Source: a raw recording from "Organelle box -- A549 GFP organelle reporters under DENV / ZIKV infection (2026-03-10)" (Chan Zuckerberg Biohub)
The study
Live A549 human lung adenocarcinoma cells, each well carrying one GFP-tagged organelle marker, were imaged in 3D every 6 h on a spinning-disk confocal, in two uninfected wells, one dengue virus well and one Zika virus well per marker.

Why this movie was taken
It is one of 16 fields from dengue well C4 with the SLC3A2 marker; the collection allows comparison with Zika (D4) and uninfected (A4, B4) fields. It was not selected for what it shows and may be uneventful. Left: GFP-tagged SLC3A2, a plasma membrane marker, as a maximum projection that may not span the full cell depth (gamma 0.7, fixed contrast; the brightest parts can saturate). Right: label-free phase reconstructed from brightfield, one plane. Four frames, at 0, 6, 12 and 18 h after the first; filming began a few hours after virus was added, dose not given. 0.353 µm per pixel. No channel reports which cells are infected. Cells can move, divide or detach unseen between frames. Bleaching, drift and focus are uncorrected; fields of one well may overlap and are not independent replicates.

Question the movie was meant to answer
Do the SLC3A2 signal, cell shape or cell number change over 18 h in a dengue-exposed well, and does any change differ from that in uninfected and Zika wells?

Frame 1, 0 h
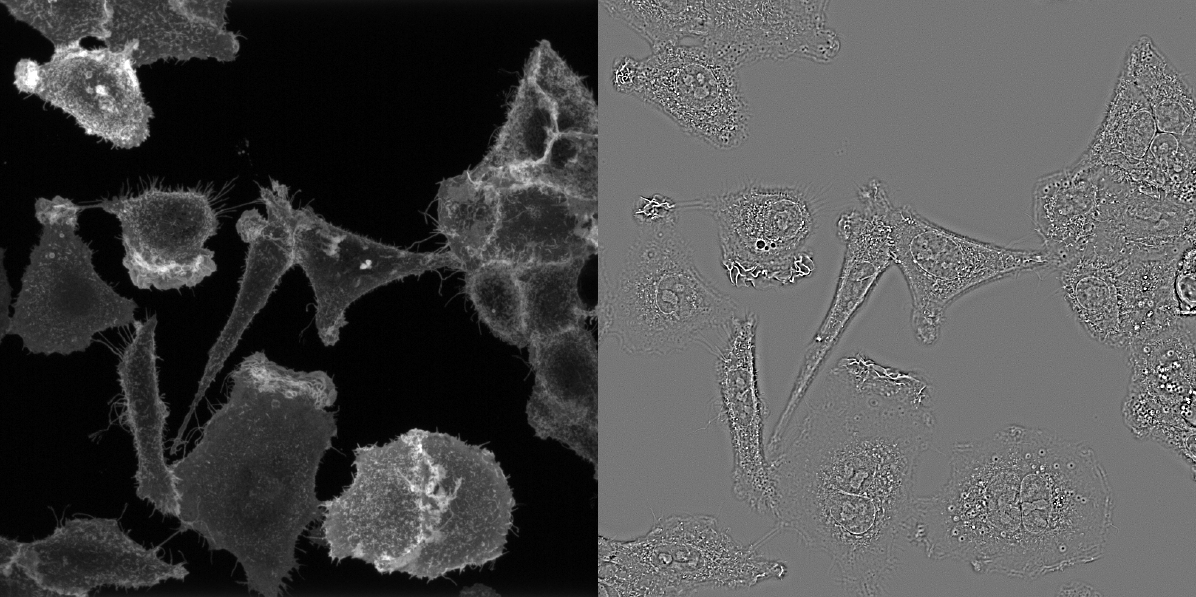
These A549 cells carry GFP on SLC3A2 (CD98 heavy chain), a single-pass glycoprotein that escorts amino-acid transporters such as LAT1 and xCT to the plasma membrane and supports integrin signalling. The tag therefore outlines the cell surface wherever membrane is exposed, folded or pressed against a neighbour. Dengue is known to enter by endocytosis, replicate on remodelled ER membranes and leave through the secretory pathway, so any effect on SLC3A2 would probably be indirect, through protein synthesis, trafficking, stress or death. Nothing here identifies infected cells.

A few hours into exposure, the cells look attached and motile. Several push out ruffled lamellipodia, where SLC3A2 is bright because membrane is folded and stacked, with matching dense ridges in phase. Fine filopodia or retraction fibres fringe many edges, and spindle-shaped cells sit beside broad, flat ones. A cohesive island shares SLC3A2-rich borders, where two membranes adjoin. Surface brightness varies widely between cells, probably from differences in expression as well as in thickness and folding. A few bright intracellular-looking patches could be endosomes or dorsal folds; the projection cannot separate them. Nuclei and nucleoli look intact in most cells, some cells contain vesicles, and there is no widespread rounding or blebbing. This is the baseline for later change.

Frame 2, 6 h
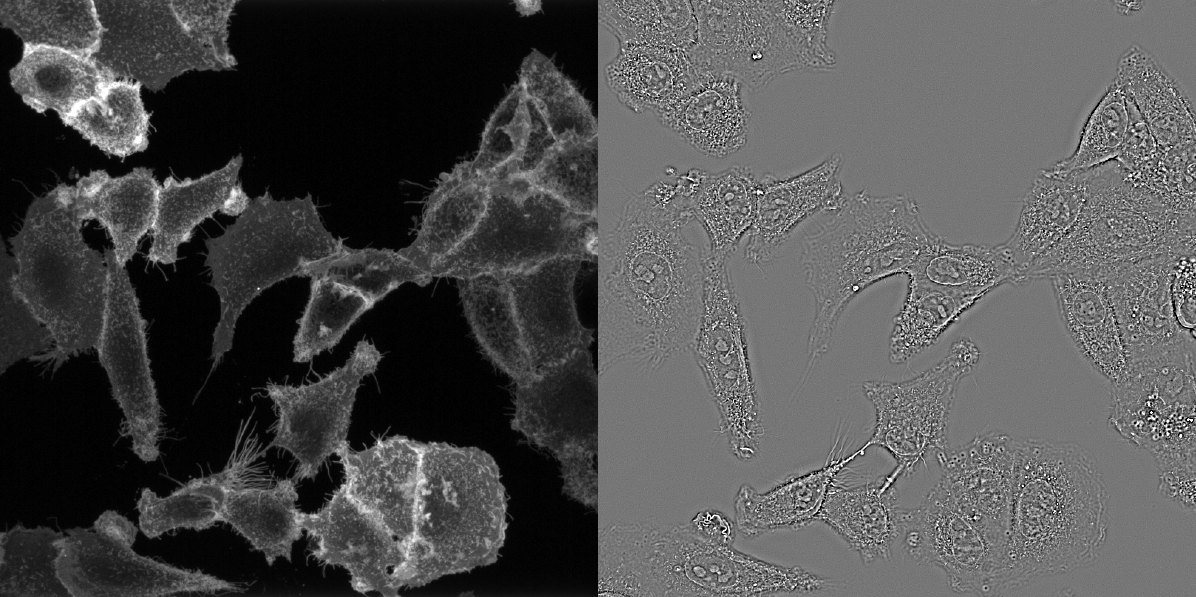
The cells keep migrating and most probably go through a burst of division, with no visible dengue-related damage. In five places a cell with one nucleus at 0 h has given way to two smaller adjoining cells: the very bright upper-left cell, the formerly ruffled cell near the left, the triangular central cell, a wedge-shaped cell of the cohesive island, and one of the two SLC3A2-bright cells at lower right. That bright group now has three nuclei and a new diagonal SLC3A2-rich border, while its older irregular seam has straightened. A549 cells divide about every 21 h in other work (PMC4964947), so this is plausible in 6 h, but mitosis was not seen and migration could contribute.

The broad ruffled cell, which held two closely apposed nuclei, is no longer recognisable. Three compact cells lie in and beside its area, joined by thin bridges and a fan of long, parallel, SLC3A2-positive fibres. Division of a binucleate cell is possible, and the fibres are probably retraction fibres, but neighbours could also have moved in. The large ruffles have gone, though smaller folded tips have appeared elsewhere, as lamellipodia turn over.

SLC3A2 stays at the surface without general loss, and nuclei look mostly intact. Infection has no readable signature here yet.

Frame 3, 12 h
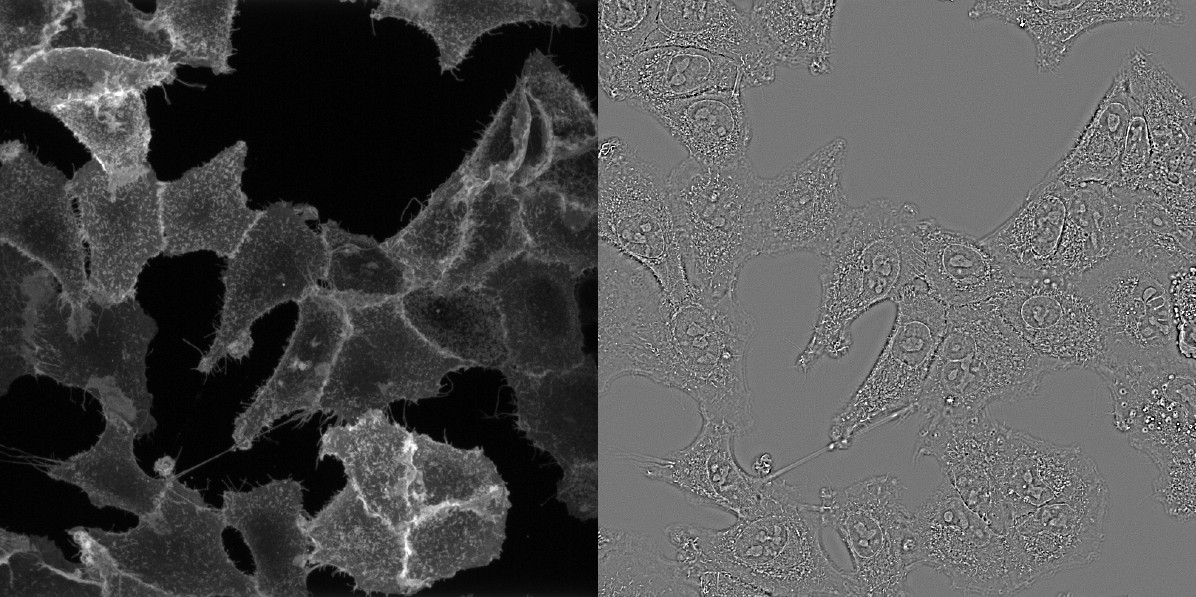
The cells keep growing and spreading, turning scattered individuals and small groups into a more continuous sheet. In the SLC3A2-bright group at lower right, a new membrane border separates two smaller cells, each with a nucleus, where one large cell lay. A division in the gap is the likeliest explanation, though mitosis was again not seen.

The bright pair at left has flattened and dimmed while keeping its shared border. Compact cells unfolding their surface membrane, and so stacking less SLC3A2 in projection, would explain this without protein loss. That fits daughters respreading after division. Short SLC3A2-positive projections, probably microvilli, still cover many cells.

Migration has remodelled the centre: the fan of fibres has gone, a long trailing tail has shortened, and a thin membrane tether now spans a gap, probably stretched as cells moved apart. A small rounded body beside it could be a bleb or fragment. One cell at the right edge has conspicuous vesicles, which are not specific to dengue. Widespread cytopathic change is still absent.

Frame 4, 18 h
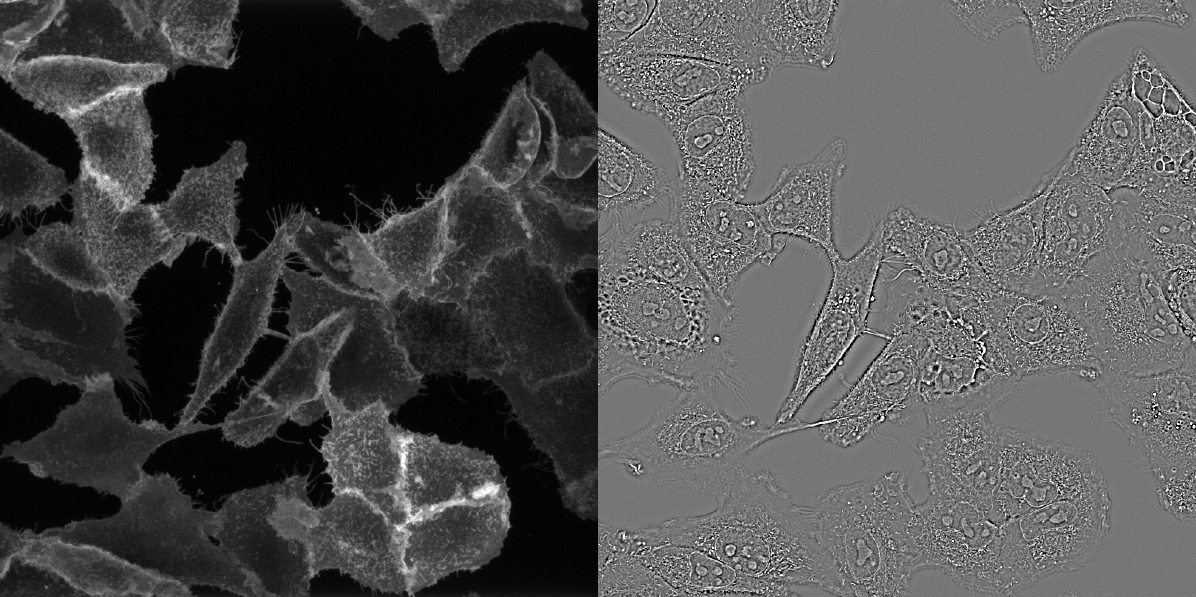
The cells keep moving and remodelling contacts, and three now contain conspicuous vacuoles that were not apparent 6 h earlier. The central cell has narrowed into a spindle and lost most of its broad contact with neighbours. Thin SLC3A2-positive bridges cross the new gap, and a narrow neck joins it to the cell above, probably because actomyosin contraction pulls edges apart faster than adhesions release. The long tether from the lower-left cell persists. Contact is lost locally, while cells still cover about two-thirds of the field. The bright lower-right group stays cohesive, with SLC3A2 concentrated at its borders.

Large vacuoles, roughly 4-6 µm across, pack an upper-right cell like a honeycomb; smaller ones ring the nucleus of a left-hand cell and line the cell body of one near the centre. SLC3A2 does not obviously outline them. Sharper focus could accentuate the small ones but hardly create the honeycomb. Swollen endosomes, lysosomes or ER, macropinosomes or lipid droplets are possible; so is dengue stress. The right-edge cell keeps its separate, older population of small vesicles.

Mean SLC3A2 signal over the cell area is now about 15-20% below its starting level, although the total over the field is similar or slightly higher. Flattening, focus, bleaching or a real fall could explain it. Most nuclei look intact, without widespread rounding.

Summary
SLC3A2 (CD98 heavy chain) carries amino-acid transporters to the cell surface and supports integrin signalling (PMC10562705). Its GFP tag therefore follows the membrane that A549 cells use to feed, adhere and crawl. At 0 h, several cells extend SLC3A2-rich ruffles, and spindle-shaped cells sit beside broad, flat ones. By 6 h those large ruffles have gone, and adjoining pairs lie where five single cells had been, probably after unseen divisions. Three compact cells, joined by thin bridges and a fan of fibres, occupy the place of a broad cell with two nuclei. By 12 h the cells have spread into a more continuous sheet, and a second cell of the bright lower-right group has probably divided.

By 18 h the central contacts have partly reopened, leaving a spindle cell tethered by thin bridges, while the bright group stays together. Three cells have become conspicuously vacuolated. Throughout, most cells stay attached with intact-looking nuclei and surface SLC3A2, as in a growing, motile culture without widespread cytopathic damage.

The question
The movie answers this only partly. SLC3A2 stays at the surface, but its mean signal over the cell area holds from 0 to 6 h and then falls, to about 15-20% below the start at 18 h. The total over the field does not fall, because cells cover 66% of it instead of 48%; cells that flatten, such as the left-hand pair, dim without losing summed signal. Cell shape changes repeatedly, and cell number probably rises, with most new pairs by 6 h, though division and migration cannot be fully separated.

A second dengue field fell by a similar amount (13-18%). Two uninfected fields held or rose (0 to 12%), and two Zika fields fell by 1-6%. That is a lead, not a dengue effect: few fields, one dengue well, different starting densities and uncorrected focus. Cell cover grew in every field examined, so spreading is not specific to dengue. Both Zika fields contained collapsed or blebbing, vesicle-packed cells at 18 h, which this field lacks. Infected cells are unmarked, so no change can be assigned to infection.

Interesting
1. SLC3A2 brightness seems to run in families. The lower-right group stays bright as it goes from two cells to three by 6 h and four by 12 h, and the upper-left bright cell is replaced by bright cells. Heritable reporter expression is likely (moderate confidence). Frequent imaging with lineage tracking and single-cell quantification would test it.

2. There seem to be two kinds of vacuolation. A right-edge cell holds small vesicles at all four times, and similar vesicle-rich cells occur in an uninfected field, so these need not be viral. The honeycomb vacuoles and two vacuole-ringed cells appear only at 18 h; no such honeycomb was seen in the two uninfected fields at that time, but one cell cannot establish a cause. LysoTracker, dextran uptake, and ER and lipid markers would identify the compartments, and staining for dengue NS3 or double-stranded RNA would test a link to infection.

3. Thin SLC3A2-positive bridges join cells at 6, 12 and 18 h, and one long tether persists from 12 to 18 h. Retraction tethers are most likely; open tunnelling nanotubes are possible but speculative. Minute-scale 3D imaging, actin labelling and dye transfer would separate them.

